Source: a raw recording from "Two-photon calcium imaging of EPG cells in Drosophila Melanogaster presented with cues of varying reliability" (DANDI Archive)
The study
The authors image EPG neurons, the head-direction (compass) cells, in head-fixed Drosophila walking on an air-supported ball, with visual and/or wind cues of varying reliability. They ask how cue reliability shapes the head-direction signal, and how cues are combined and learned.

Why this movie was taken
One of many recordings; here the contrast of a closed-loop visual cue (moving with the fly's own turns) changes every 200 s. Adult female, fly 15, 60D05/GCaMP7f; GCaMP7f brightens with calcium. The protocerebral bridge runs across the frame; each half maps the full circle of directions. Top: fluorescence, mean of 12 planes. Bottom: rise above each pixel's 20th percentile in this clip; leftover brain movement also shows. Clip 0-59.46 s, 183 frames, about 0.33 s apart, 3 volumes averaged per frame. Bright stripe until 19.8 s (about frame 61), then darkness. Ball heading, cumulative degrees: -11 to 110 in samples before the switch; 257 at 24 s, 0 at 27 s, -140 at 33 s, 223 at 37.5 s, 204-261 until 54 s, 442 at 58.5 s. Rigid motion correction, fixed contrast, rotated 90 degrees, possibly mirrored; scale not recorded.

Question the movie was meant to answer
How does the pattern of EPG activity along the bridge behave with a bright stripe and in darkness, and how does it relate to the fly's turning?

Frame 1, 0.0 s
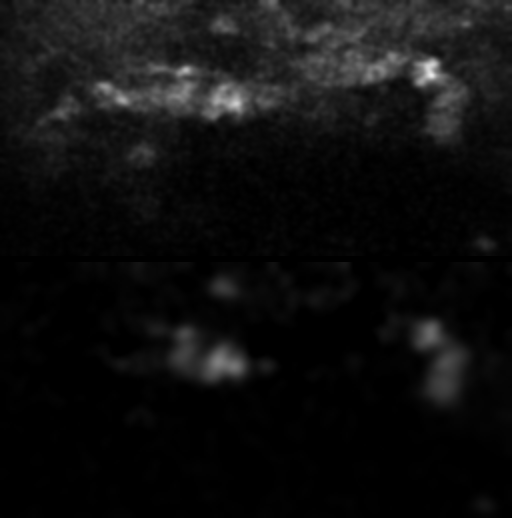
EPG neurons are the fly's compass cells. From other work, their dendrites tile the ellipsoid body and their axons end in the glomeruli of the protocerebral bridge, where each half repeats the full circle of directions. One heading should therefore appear as two bumps at matching places in the two maps. Recurrent excitation through partner neurons and broad inhibition, largely via Delta7 cells, keep activity to one direction. PEN neurons push it round as the fly turns, while visual ring neurons anchor it to landmarks through plastic inhibitory synapses. The experiment will remove the landmark, leaving mainly self-motion signals to update the compass.

Now, with the bright stripe on, the network holds one clear heading. GCaMP7f calcium is raised in two separate stretches: the part of one half toward the midline, and the outer, bent end of the other half. Because the map runs the same way across both halves, inner on one side and outer on the other is what a single direction predicts. The remaining glomeruli are visible from baseline fluorescence but show little rise, consistent with inhibition away from the bump. Small spots outside the bridge may be other EPG neurites or residual movement. One frame cannot show whether the bump follows turning.

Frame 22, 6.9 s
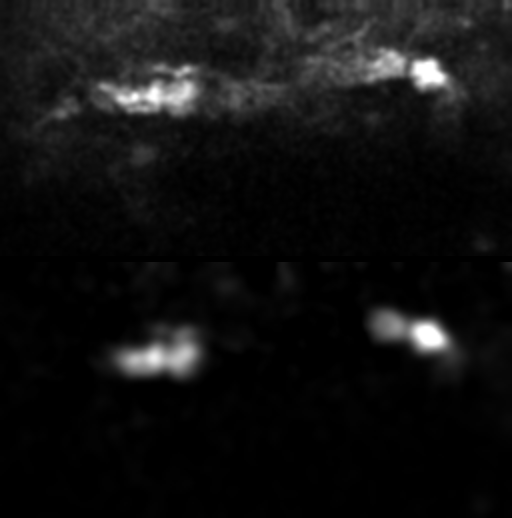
The EPG network flicked its heading estimate between neighbouring directions, settled, and then began to move on, keeping a single bump throughout. In one half calcium shifted from the inner part outward, and in the other from the bent outer end toward the midline. This is the same direction along the bridge in both, by about one and a half glomeruli overall, which strengthens the reading of one direction copied twice. Advances of about one glomerulus came at 0.7, 2.3 and 3.6 s. The first two were undone within 0.3-0.7 s, the third held until 6.5 s, and the bump was stepping on again at 6.9 s. The vacated glomeruli dimmed, as expected if inhibition follows the bump.

Heading stayed within 12 degrees up to 3 s, then reached 18 by 4.5 s and 25 by 6 s, so the lasting advance fits a small turn, with PEN input and the moving stripe shifting the bump together. The early flicks fall between samples and could be quick turns or jitter. GCaMP7f was also brighter at the advanced positions; resting fluorescence is higher there too, so unequal labelling probably contributes.

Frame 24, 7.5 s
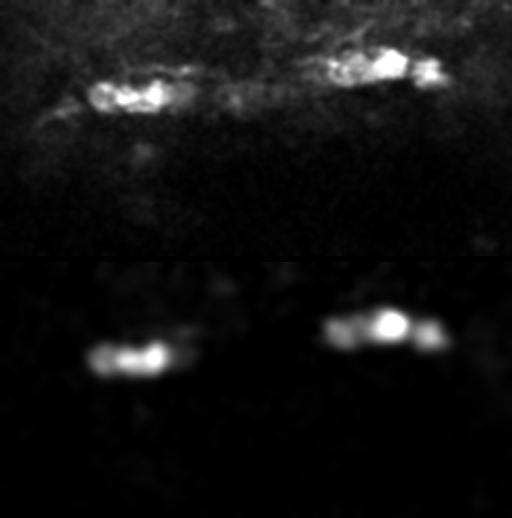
The EPG network is moving its heading estimate on in the same direction, now fast enough to follow the handover between neighbouring glomeruli. In one half the outermost active glomerulus was strongest at 6.9 s; by 7.2 s its inward neighbour had overtaken it, and by 7.5 s a third, still nearer the midline, was rising. In the other half calcium built up at the outer edge while the inner glomerulus faded almost to baseline. Both copies therefore shifted together by about one glomerulus in 0.6 s.

With roughly 45 degrees per glomerulus (PMC9477501), that is about 65 degrees per second. Heading rose 64 degrees from 6.0 to 7.5 s, and the bump moved about 69 degrees over the same time, so it kept pace with the turn. Probably PEN cells excite the leading edge while Delta7 inhibition suppresses the trailing one, with the moving stripe pushing the same way; closed loop prevents separating them. The lingering trailing signal may partly be slow GCaMP7f decay and frame averaging, rather than a broader bump.

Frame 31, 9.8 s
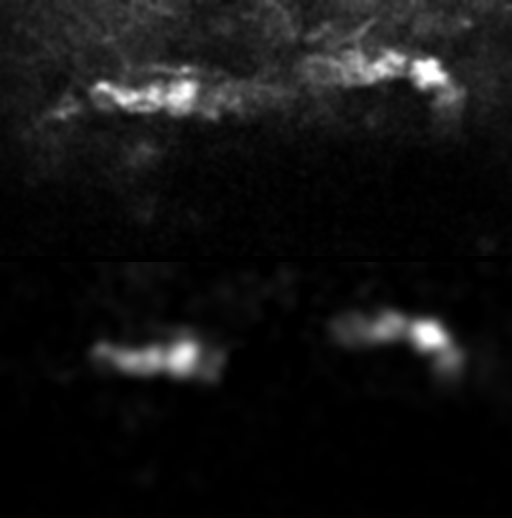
The EPG network slipped its heading estimate back slightly, carried it to its farthest point so far, then swept it quickly back toward where it had been. By 8.2 s both copies had retreated about half a glomerulus. They advanced again and peaked at 9.1 s, when one half was active nearest the midline and the outer end of the other glowed faintly. By 9.8 s the swing had reversed: calcium had returned to the outer glomerulus and bent tip of the first half, and to a glomerulus nearer the midline in the second. Both copies reversed together, so this was one estimate moving, not competing bumps.

Heading rose from 89 degrees at 7.5 s to 110 at 9.0 s, its highest so far, and the bump advanced by about the same 20 degrees. The return covered about 1.6 glomeruli in 0.7 s, roughly 110 degrees per second, probably an opposite turn signalled by the opposing PEN population and the stripe. The broad, graded pattern at 9.8 s is what frame averaging and GCaMP7f decay would leave behind such a fast sweep.

At 9.1 s one copy was very bright while the other was dim. Overall movement cannot explain that, so uneven labelling is a likely contributor to the brightness differences.

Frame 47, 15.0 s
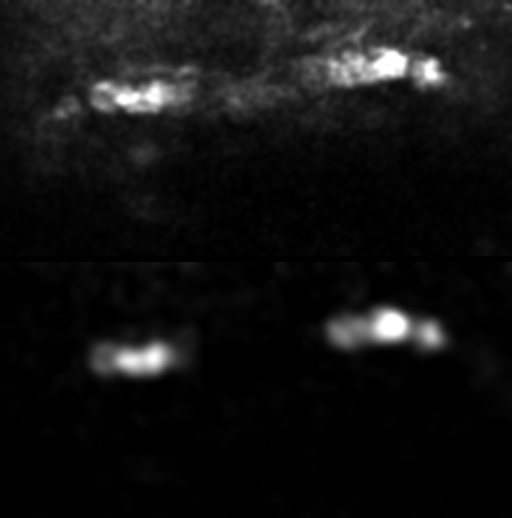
The EPG network finished its return swing, then walked its heading estimate back out over the same glomeruli. By 10.8 s the broad pattern of 9.8 s had cleared, leaving calcium at the bent outer end of one half and near the midline in the other, where it had sat around 6 s. The trailing glomeruli lit at 9.8 s were therefore transient, probably mostly slow GCaMP7f decay and averaging during a fast sweep.

After a brief advance and return at 11.4-11.8 s, both copies moved out by about one glomerulus by 12.4 s, hesitated until 14.0 s, and moved out further by 15.0 s. The bent tip is now silent, and a glomerulus nearer the midline has joined in, matched by outward spread in the other half.

These steps run at roughly 30-60 degrees per second. Heading had dropped from 110 to 20 degrees between 9.0 and 10.5 s, then rose to 57, 66 and 80 at 12.0, 13.5 and 15.0 s. The bump fell about 88 degrees and then climbed about 66, in the same order. With the stripe on, the compass is thus following the fly's turns closely and nearly one for one.

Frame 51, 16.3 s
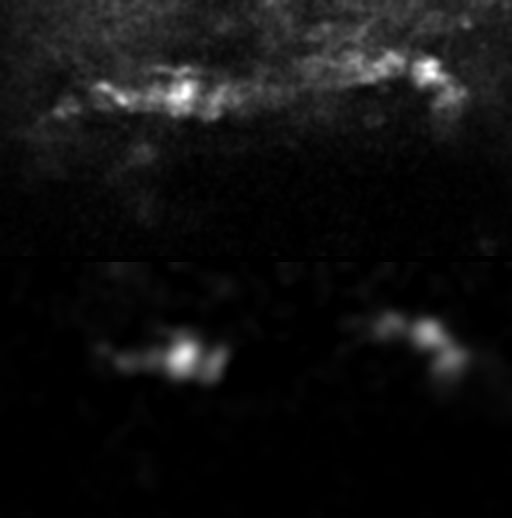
The EPG network held its heading estimate almost still, then moved it quickly back toward where it was at the start of the clip. Until 15.7 s the same glomeruli stayed active, with little change, as expected if recurrent excitation sustains the bump while the fly pauses or walks straight. By 16.0 s calcium was rising on the midline side of one copy and at the outer end of the other. By 16.3 s a further glomerulus had joined each, including the bent outer tip, while the trailing glomeruli faded.

Both copies shifted by about one and a half glomeruli in 0.6 s, roughly 115 degrees per second. Heading fell from 80 degrees at 15.0 s to 18 at 16.5 s, a drop of 62 against about 75 for the bump, so a brisk turn conveyed by PEN cells and the stripe accounts for the move.

The second copy is now dimmer. The bent tip has low resting fluorescence, so labelling or depth probably contributes, along with delayed GCaMP7f rise in newly recruited cells or a weaker bump.

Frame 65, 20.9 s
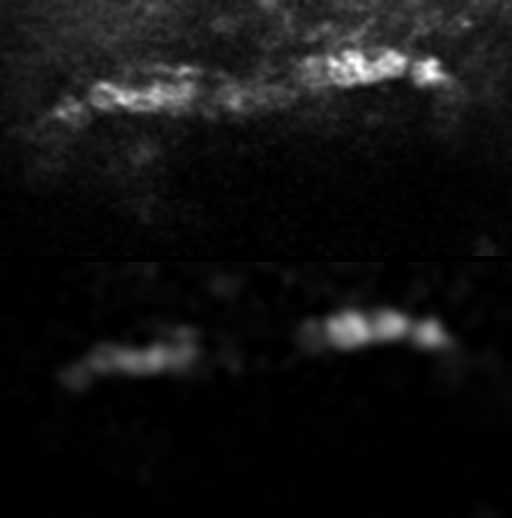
The EPG network lost its landmark during this interval, but its bump neither collapsed nor stopped following the fly. With the stripe still on, both copies stepped about one glomerulus along the map by 18.0 s, returned by 18.6 s and were compact again at 19.3 s. At 20.3 s, half a second into darkness, activity was dimmer and broader, spread toward the midline in one half and round the bent tip in the other. By 20.9 s both copies had swung the opposite way by about two glomeruli, roughly 145 degrees per second and the fastest move so far.

The fly did turn: heading went from 41 degrees at 19.5 s to 109 at 21.0 s, a rise of 68, and the bump moved about 70 over the same time. The copies moved together, so the ring probably remains one attractor, now driven mainly by PEN self-motion input and at nearly full gain. Loss of visual sharpening could explain the broadening, but the bump was about as dim at this part of the map at 0 s with the stripe on, so map position, averaging and GCaMP7f decay remain alternatives.

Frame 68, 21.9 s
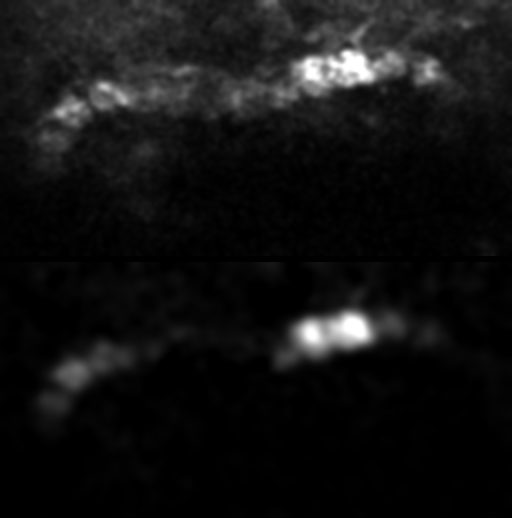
The EPG network carried its heading estimate on in the same direction as the fast swing, while tightening the bump again without a landmark. In one half the outermost active glomeruli faded by 21.2 s and their neighbours followed, while calcium rose step by step on the midline side. In the other half activity left the inner glomeruli and moved out toward the bent tip. Both copies moved about one and a half glomeruli in a second, roughly 70 degrees per second.

Heading climbed from 109 degrees at 21.0 s to 215 at 22.5 s, averaging 71 degrees per second in the same sense. With no stripe to follow, PEN input probably drives this shift almost one for one, and Delta7 inhibition probably clears the trailing side.

Calcium is now concentrated mainly in two glomeruli in the brighter copy, so the earlier broadening was not a lasting effect of darkness; averaging and GCaMP7f decay during fast movement gain weight. The other copy stayed dim, so brightening was not shared equally. Its outer glomeruli have lower resting fluorescence, which fits uneven labelling.

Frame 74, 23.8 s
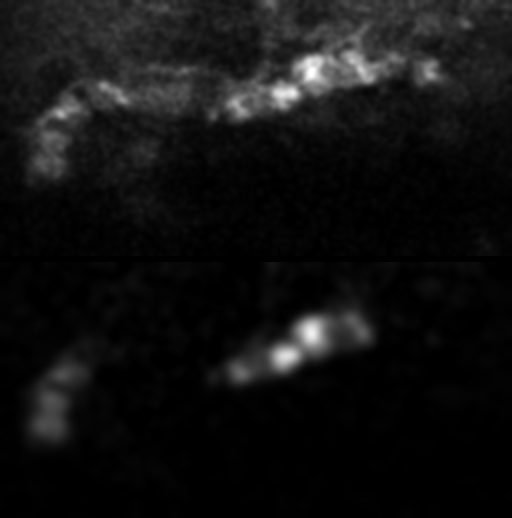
The EPG network carried its heading estimate on in the same direction, but slowly and smoothly. In the brighter copy, the outer of the two strong glomeruli faded while its midline-side neighbour took over by 22.2 s. A third glomerulus then rose steadily, and a fourth, at the midline, joined from about 22.9 s. The other copy lost its inner glomeruli and recruited the bent tip. Both shifted by a little over one glomerulus in 1.9 s, about 30 degrees per second. Heading rose from 215 degrees at 22.5 s to 257 at 24.0 s, or 28 degrees per second, so this is a gentle turn signalled by PEN cells rather than drift. Four seconds into darkness the bump has moved about 184 degrees while the fly turned 216.

Calcium in the brighter copy seems spread over about four glomeruli, with a lower peak. The innermost lies where the two halves meet and their innermost glomeruli cannot be separated, so part of this width may belong to the other copy. A real broadening from weaker sharpening in darkness is possible, but a bump straddling glomeruli or uneven labelling could also contribute.

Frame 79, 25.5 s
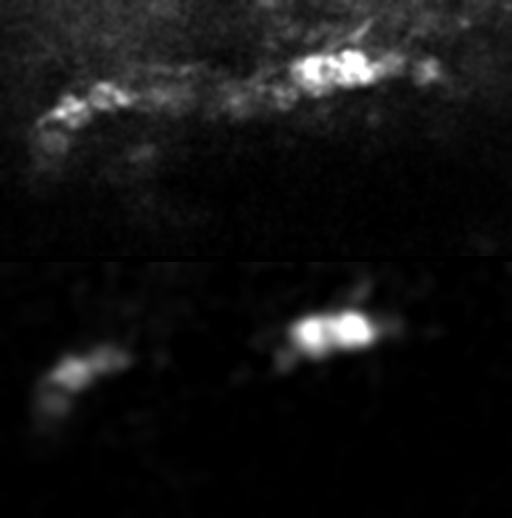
The EPG network reversed its heading estimate and tightened the bump without a landmark. In the brighter copy, the glomerulus nearest the midline faded first, then its neighbour, while the outer active glomerulus rose slowly until 24.8 s and steeply afterwards. In the other copy the bent tip fell close to baseline as calcium moved toward the midline. Both shifted by roughly one glomerulus in 1.7 s, about 30 degrees per second.

Heading fell from 257 degrees at 24.0 s to 115 at 25.5 s, 95 degrees per second, so the reversal has the sign expected of PEN cells signalling this opposite turn. Yet the bump moved only about 50 degrees while the fly turned 142, so the compass is now under-rotating, whereas it nearly kept pace in the first seconds of darkness.

Calcium is again concentrated in two glomeruli, so the width at 23.8 s was not a lasting effect of darkness. Both copies' peaks rose, favouring a stronger bump; in other flies EPG bump intensity, but not width, grows with turning speed (PMC5440168). Uneven labelling may add to it. A fine process above the active glomeruli also brightened, probably an active EPG neurite.

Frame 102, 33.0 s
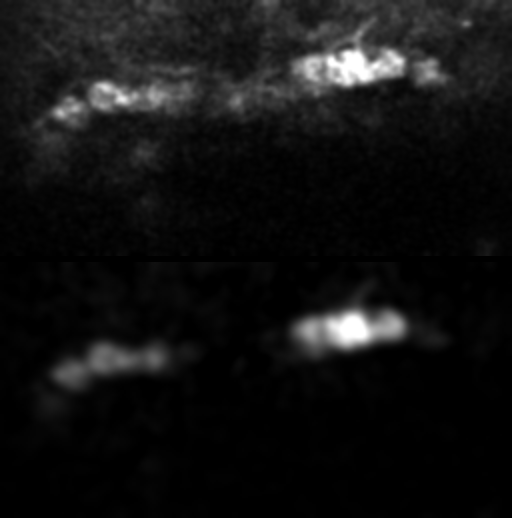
The EPG network moved its heading estimate on, let it creep back, and moved it on again without a landmark, while the bump weakened and recovered. By 27.4 s calcium had spread toward the outer end of the brighter copy. It then retreated toward the midline until 31.4 s, by about one and a half glomeruli. By 33.0 s it had advanced again by a similar amount, recruiting the outer glomerulus while the other copy left its bent tip and reached inward.

Heading fell 115 degrees from 25.5 to 27.0 s, stayed within 8 degrees until 31.5 s, then fell 135 by 33.0 s. Both advances have the right sign, but the bump covered only about 20 and 50 degrees in those times, so PEN-driven updating under-rotated in darkness. The creep between them came while heading hardly changed, so it was probably landmark-free drift, unless the fly turned and returned between samples.

Both copies dimmed around 29.4 s. The brighter copy's midline-side glomeruli recovered strongly by 31.0 s with the bump at nearly the same place, so uneven labelling cannot be the whole cause. The fly was not turning then, and low turning speed goes with a weaker bump in other flies (PMC5440168).

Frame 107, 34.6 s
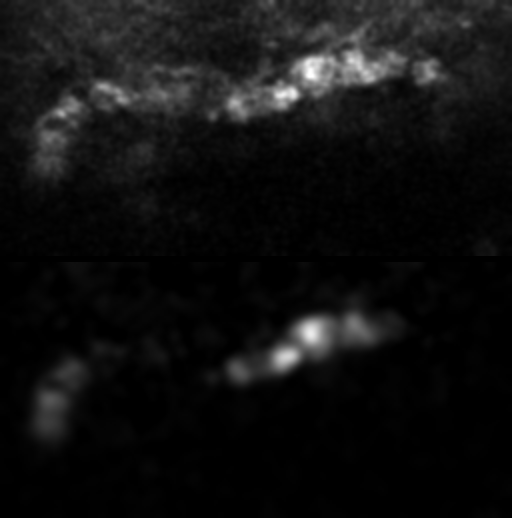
The EPG network briefly finished its previous advance, then reversed and swung its heading estimate quickly back in darkness. At 33.3 s the brighter copy still reached slightly farther outward. From 33.7 s its outer glomeruli faded in sequence while calcium rose glomerulus by glomerulus toward the midline, and the other copy emptied its inner glomeruli into the bent end.

Both copies moved about two glomeruli in 1.3 s, roughly 70 degrees per second. Heading rose from -140 degrees at 33.0 s to -46 at 34.5 s, about 63 degrees per second, and the bump moved opposite to its shift during the earlier fall in heading. PEN input therefore probably drives this reversal. From sample to sample the bump covered about 66 of 94 degrees, a smaller shortfall than in the preceding falls, and the true turning point is not sampled.

The brighter copy again seems to span about four glomeruli with a lower peak, much as at 23.8 s near the same position. Position-dependent labelling and the merged glomeruli at the midline thus gain weight, alongside averaging and GCaMP7f decay; fast turning alone evidently does not guarantee a brighter bump.

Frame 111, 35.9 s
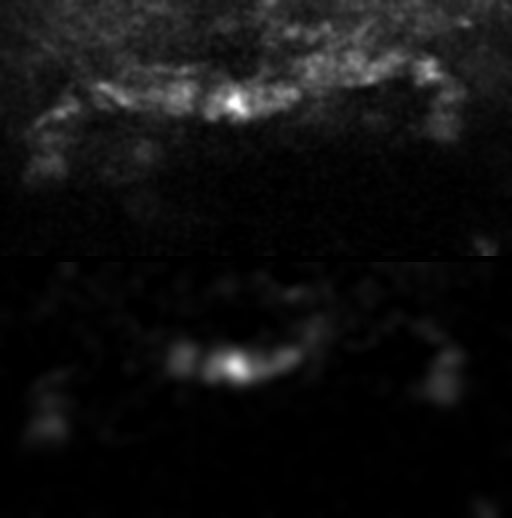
The EPG network kept rotating its heading estimate the same way and carried it across the seam of the circular map. In the brighter copy, the outer glomeruli faded in turn, and by 35.3 s the strongest activity had passed to the midline, where the two halves' innermost glomeruli merge. That half's opposite, bent end then began to glow and strengthened to 35.9 s. The other copy drained into its outermost tip, which dimmed as its own midline-side glomerulus lit up. Activity in these separate places is therefore one direction wrapping round, not several competing bumps, because each half's ends represent neighbouring headings in the ellipsoid body.

The shift was about two glomeruli in 1.3 s, roughly 70 degrees per second. Heading rose 189 degrees from 34.5 to 36.0 s, or 126 degrees per second, so the bump covered only about half of this fast turn. PEN input probably still drives it in darkness, but at reduced gain. Residual brain movement is too small to produce the ordered rise at the faint tip, which supports real recruitment.

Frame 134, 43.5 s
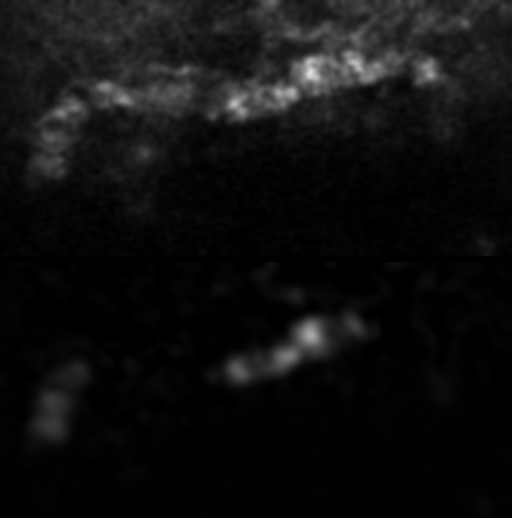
The EPG network pushed its heading estimate about one glomerulus farther across the seam, then slid it back in darkness. To 37.9 s, calcium grew in the dimmer copy's midline-side glomeruli and along the brighter copy's bent end. Both then faded quickly, and by 39.2 s the bump had gone back nearly two glomeruli. It stayed broad and dim with little net movement through 40.8 s. It narrowed by 42.1 s, and by 43.5 s the brighter copy had moved outward while the other refilled its bent end, in step.

The whole advance since 33.3 s was about five glomeruli, roughly 235 degrees, while heading rose 363 degrees from 33.0 to 37.5 s. PEN-driven updating therefore under-rotated over the whole turn.

The rapid slide back of about 80 degrees came while heading fell only from 223 to 204, so landmark-free drift probably contributed, unless a turn fell between samples. The last step, by contrast, matches a heading fall from 261 at 42.0 s to 227 at 43.5 s. The broad bump again suggests weaker sharpening in darkness, but it was temporary and sat where the two halves meet.

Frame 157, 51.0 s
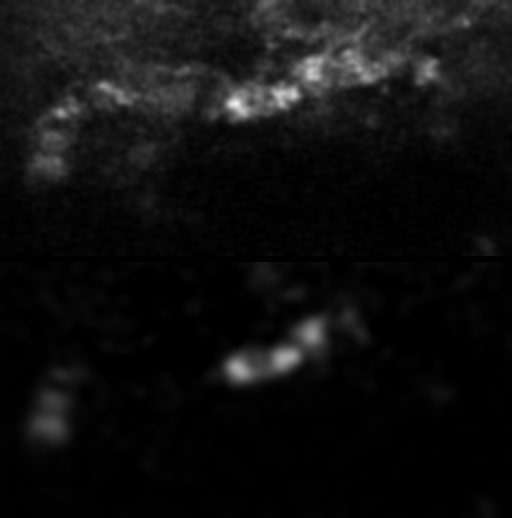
The EPG network held its heading estimate nearly still, letting it creep toward the midline in the brighter copy, apart from one brief flick. The outermost of its three strong glomeruli led until 46.7 s, then weakened through 48.4 s as the midline-side one strengthened. In the other copy, calcium withdrew from the inner stretch and settled in the bent tip, so both copies moved together. The shift was less than one glomerulus from 45 to 49.7 s.

Heading rose gently from 213 degrees at 45.0 s to 252 at 51.0 s, so a slow turn can explain most of the creep. About 30 s into darkness, recurrent excitation and Delta7 inhibition probably still sustain one bump, and drift is evidently not always fast.

At 50.3 s both copies jumped outward or inward together by almost one glomerulus and flared, then slipped back by 51.0 s. This could be a quick turn and counter-turn between heading samples, or a brief fluctuation. All three glomeruli stayed brighter at 51.0 s than before it, suggesting a short rise in network drive.

Three glomeruli stayed active while the bump barely moved, so motion averaging and GCaMP7f decay cannot explain that width, although the innermost may include the other half's.

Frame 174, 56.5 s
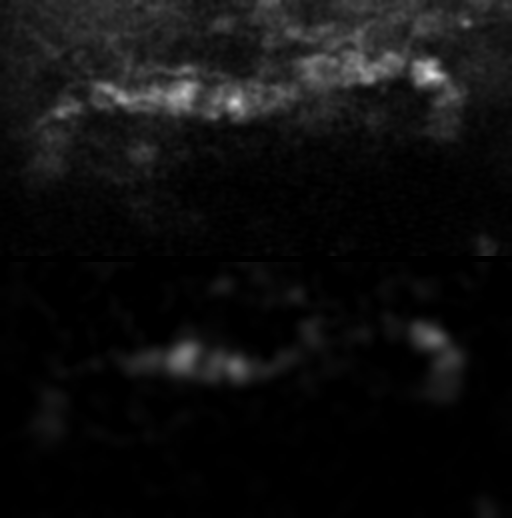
The EPG network weakened its nearly stationary bump, nudged it backward, then swept it across the seam of the map in darkness. From 51.0 to 53.6 s both copies dimmed in the same glomeruli, while heading stayed between 249 and 258 degrees. A fly that was hardly turning would give the network less drive, as bump intensity rises with turning speed in other flies (PMC5440168).

At 54.6 s calcium reached slightly farther outward in the brighter copy and inward in the other. By 55.5 s the direction had reversed. By 56.5 s the brighter copy's outer bend and the other copy's midline-side glomeruli had filled, while the latter's bent tip fell close to baseline. This is one heading wrapping round, as at 35.9 s.

The sweep covered about two and a half glomeruli in 1.9 s, roughly 60 degrees per second. Heading rose from 249 degrees at 54.0 s to 368 at 55.5 s, 79 degrees per second, and the bump moved the same way as in the earlier rise, but only about 55 degrees over those samples. PEN input therefore probably still drives updating without the stripe, at about half gain.

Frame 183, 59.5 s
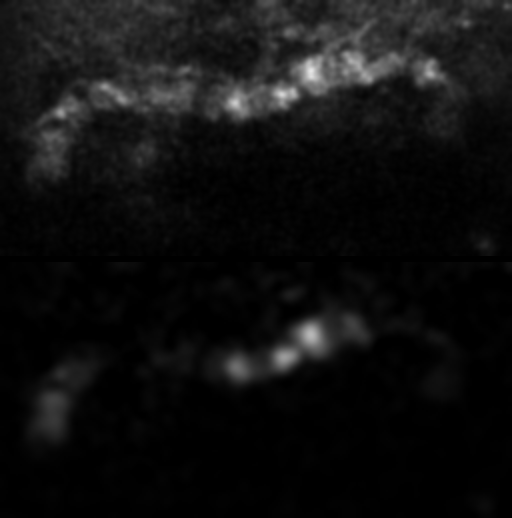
The EPG network moved its heading estimate to a distant part of the map by a handover rather than a clean slide. From 56.8 s, calcium rose in the midline-side glomeruli of the brighter copy while its outer bend stayed active. In the other copy the old peak also held in place as the bent tip stayed faintly lit. By 58.2 s the old sites had largely faded. The two sites lie about three glomeruli apart and coexisted for about a second, with only weak activity between them, so frame averaging alone cannot explain this. Two weak bumps may briefly have competed in darkness before Delta7 inhibition left one, though slow GCaMP7f decay or weak labelling between them could disguise a fast sweep.

Heading was 437 degrees at 57.0 s and 442 at 58.5 s, yet the bump moved by roughly 120 degrees. A turn of the fly therefore does not account for the handover, unless a large turn was made and undone between samples; instability of a weakened attractor is the likelier guess.

The bump then strengthened and shifted by less than one glomerulus along the rising-heading direction, to the seam, by 59.5 s. Forty seconds into darkness, the network still settles on one heading, no longer reliably tied to the fly's turns.

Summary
EPG neurons form the fly's compass: both bridge halves carry copies of one heading. From other work, recurrent excitation and Delta7 inhibition maintain the bump, PEN neurons turn it, and visual inputs anchor it; only EPG calcium was imaged here.

With the stripe on, both copies shuttled together over about three glomeruli, reaching farthest near 9.1 s, returning by 10.1 s, advancing again by 15.0 s and returning by 16.3 s. After darkness at 19.8 s the bump persisted and moved steadily on by five glomeruli until about 24 s. It reversed as heading fell, drifted back at 27-31 s while heading was flat, and moved the opposite way from 33.3 s, wrapping across the map's seam by 35.9 s. It slid back at 38-39 s, then stayed nearly still until 54 s, apart from a flick at 50.3 s. It swept across the seam by 56.5 s and passed to a distant site by 58.2 s.

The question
With the stripe, bump position followed heading almost one for one: over 14 samples the correlation was 0.98 and the typical error about 9 degrees, assuming 45 degrees per glomerulus. For about 4 s after the switch it still kept pace (184 of 216 degrees). Later dark turns moved it the right way but mostly by a third to two thirds of the turn, and it also moved without a turn (27-31, 38-39, 57-58.5 s). One heading, usually copied in register, nonetheless survived 40 s of darkness.

Darkness is not clearly what dims or widens the bump. Relative to resting fluorescence its peak differed little from that under the stripe until the last seconds, and the bump visited mostly different glomeruli, with the halves' innermost ones merging at the midline.

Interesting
1. From 40.5 to 54 s the bump sat within about 30 degrees of the position the stripe-on mapping predicts for that heading, after having been up to half a turn off. This may be chance, or the map may have been restored, for instance by a weak remaining cue. Confident in the measurement, unsure of the cause. Test: repeat many dark blocks and ask whether the offset returns more often than chance.

2. Two sites coexisted at 56.8-57.8 s before one remained, while heading changed by only 5 degrees. Competing bumps could let a weak, landmark-free compass jump, but a fast sweep with slow GCaMP7f decay could look similar. Low to moderate confidence. Test: image faster without averaging, and weaken Delta7 output to see whether double bumps become common.

3. Bump brightness depends on place and perhaps on turning. The bent ends rest at about a quarter of the fluorescence of the middle glomeruli yet rise at least as much in proportion, so labelling or depth sets much of the apparent strength. In darkness total activity was also higher during larger turns (rank correlation about 0.5, 25 intervals), in line with other flies (PMC5440168), but position was not matched. Test: relate amplitude to turning and forward speed at matched bump positions, with a calcium-independent control.

